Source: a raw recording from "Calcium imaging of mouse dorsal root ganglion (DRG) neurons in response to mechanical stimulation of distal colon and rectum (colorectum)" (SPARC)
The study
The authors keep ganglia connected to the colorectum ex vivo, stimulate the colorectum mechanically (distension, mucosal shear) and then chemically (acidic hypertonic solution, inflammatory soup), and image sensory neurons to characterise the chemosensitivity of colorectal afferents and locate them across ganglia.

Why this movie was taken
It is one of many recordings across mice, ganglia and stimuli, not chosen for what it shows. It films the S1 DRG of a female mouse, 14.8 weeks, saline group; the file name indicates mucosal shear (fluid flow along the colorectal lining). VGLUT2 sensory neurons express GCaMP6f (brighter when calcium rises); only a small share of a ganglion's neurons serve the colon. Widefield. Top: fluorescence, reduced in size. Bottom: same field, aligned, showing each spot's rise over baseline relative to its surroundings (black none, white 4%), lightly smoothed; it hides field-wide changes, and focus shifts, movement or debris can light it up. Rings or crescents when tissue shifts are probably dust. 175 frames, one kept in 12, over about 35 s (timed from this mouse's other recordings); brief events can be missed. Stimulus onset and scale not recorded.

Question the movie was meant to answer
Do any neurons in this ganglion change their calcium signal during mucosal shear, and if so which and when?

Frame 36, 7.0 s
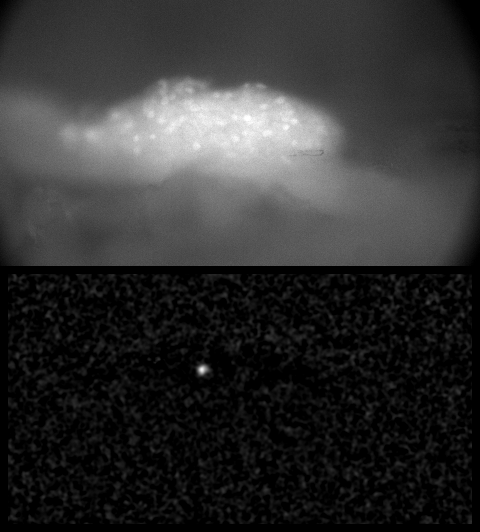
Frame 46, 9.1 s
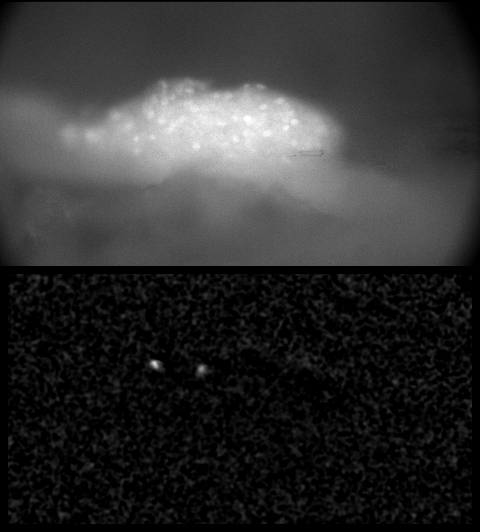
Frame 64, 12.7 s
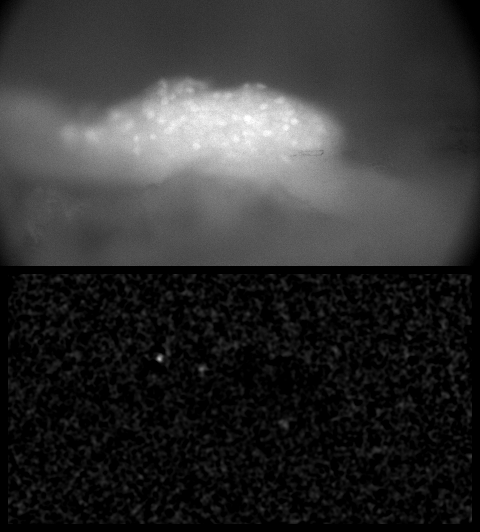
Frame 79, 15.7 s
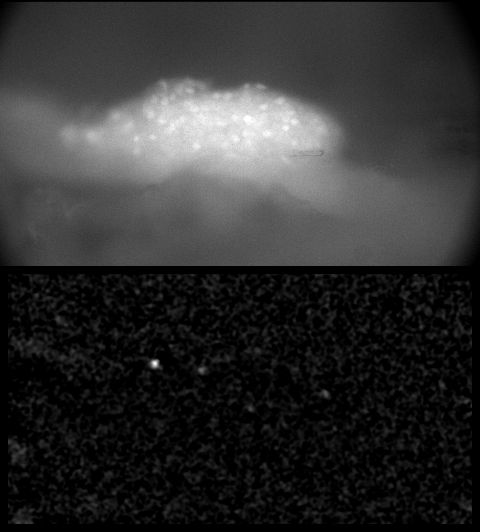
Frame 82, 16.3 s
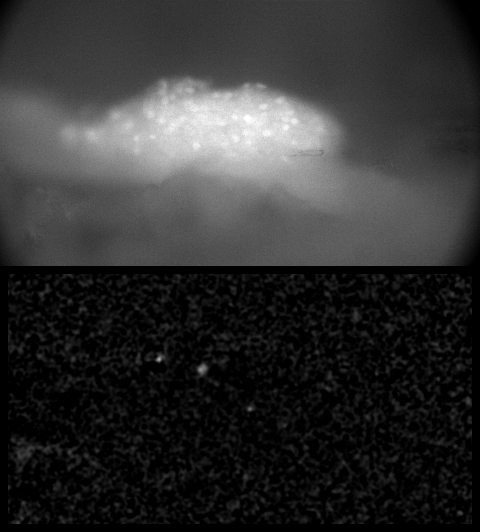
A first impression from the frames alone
One body neuron holds raised calcium for about 13 s, waxing and waning instead of adapting. Frames: a round, fixed patch is just detectable at about 4.6 s, near full strength by 6.4 to 7.0 s (about 4 to 5%), dimmer at 8.4 to 9.1 s, strong again at 11.9 to 12.1 s, almost gone at 12.9 s, then strong from 16.3 to 17.5 s before falling by 18.7 s. It keeps its place in both positions of the jittering shoulder signal, so displacement does not explain it. Known: GCaMP6f fades within about a second after a burst, so calcium entry must have been renewed repeatedly. Inference: irregular or bursting discharge during a maintained stimulus. Uneven flow, gut-wall contractions or spontaneous firing would give the same trace. The summary reports no rise in this cell in the probable distension recording, which would fit a mucosal afferent, but there was one trial of each stimulus.

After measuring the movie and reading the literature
Colon nerve cell active during probable gut flow
One sensory neuron in one mouse ganglion stayed unevenly active for about 21 seconds, nearly the same period in which the tissue was shaking (probably from fluid flowing through the colon), and was silent in the probable colon-stretching recording; its ups and downs are no larger than random firing at a constant rate would give.

This rests on one cell in one trial. There is no flow log, no repeat, no no-flow recording and no spike record, so the cause is untested. The test of its most interesting feature went against it: random firing at a constant mean rate of roughly 2-4 spikes per second, seen through GCaMP6f decay, gives waves as large as those observed. Bursting or uneven flow is not required.

What is seen is solid. One neuron in the body of this S1 ganglion leaves baseline at about 4.2 s, reaches 4.5%, dips to 2.7%, recovers to 3.5%, falls to 1.5% near 12.8 s and returns to 3.5% at 17 s. Half of 64 control places never exceed 0.4%. The spot is round and fixed. It is in the deposited fluorescence without registration, and half-pixel shifts or strong blur change it by under 0.5%. Neither the smoothing of the lower panel nor the frame thinning could have produced the rise, though thinning hides single spikes. Of three places in the ganglion exceeding 2%, only this fixed one shows a long rise.

The first reader's window was too short: the signal returns to 3.1-3.7% at 23.5-25 s, so activity spans about 21 s. It does decline, from 3.0% to 2.0% between halves, more than constant-rate firing usually gives.

Ganglion jitter begins at 3.4 s and ends near 25.5 s, presumably with the flow; that is an inference, since the distension movie jitters too. The cell's activity tracks this window with a one-second lag, but about 5% of random shifts would do as well. In the probable distension movie the same soma is in focus and flat, where a quarter-size response would have been visible. By the authors' rule it is a candidate mucosal afferent.

Other evidence against a stronger reading: motion and brightness terms explain 45% of the whole trace because they share its window, and small sideways shifts correlate at 0.40 within it, though they are too small to matter. In the only other shear movie opened, the responding L2 cell was active for just 2.3 s: 0 of 1 repeats.

The nearest paper opened, PMC7991386, already reports low-rate spikes during shear and summing transients. What remains new is one cell's time course. This is an expected response, better timed and with its waves explained more simply.

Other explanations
For the rise:
1. Spontaneous firing unrelated to flow, ~10%. For: one trial, coincidence only ~5% by chance. Against: silent before, after and through 35 s of the distension movie.
2. Mechanical pull on root or soma instead of a colonic ending, ~7%. Against: the distension movie moves the ganglion similarly, no response.
3. Artefact of motion, focus, dust or processing, ~3%. Against; it is in the unregistered upper panel.

For the waves:
4. Chance clustering of spikes at a constant mean rate: sufficient, and the simplest, ~50%.
5. Uneven shear at the ending, ~25%: untested; ganglion jitter does not predict the waves but is a poor, aliased flow meter.
6. True bursting by the afferent, ~15%: not needed, not excluded.
7. Gut-wall contractions, ~10%: nifedipine is in the 2019 bath but not listed in the 2021 chamber Krebs; no gut video.

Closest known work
Nearest: PMC7991386 (opened; the dataset's paper). Same method, stimulus and class, and low-rate discharge to shear. What is left as new: only the time course of one cell in one trial, not described in the passages read.
PMC6513768 (opened in part): same lab; shear at 20-30 mL/min in 27-s recordings; Figure 3C caption gives a typical shear response (figure not seen); transients return to baseline in 1-2 s; S1 holds 8.3% of 791 colorectal afferents. Differs: no within-trial time course in the passages read.
PMC6288476 and PMC3791392: found by search, openings only, not opened.

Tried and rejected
- Motion and focus as source: shifts, blur, opposite-displacement frames, unregistered trace.
- Waves tied to dy jitter amplitude or mean dy: no relation.
- Regular rhythm: no strong autocorrelation period.
- Shared modulation with three other spots: r -0.17 to -0.34.
- Missed weak distension response: injection test.
- 13 s limit: activity returns at 23.5-25 s.
- Waves as evidence of bursting: not needed, constant-rate Poisson firing suffices.

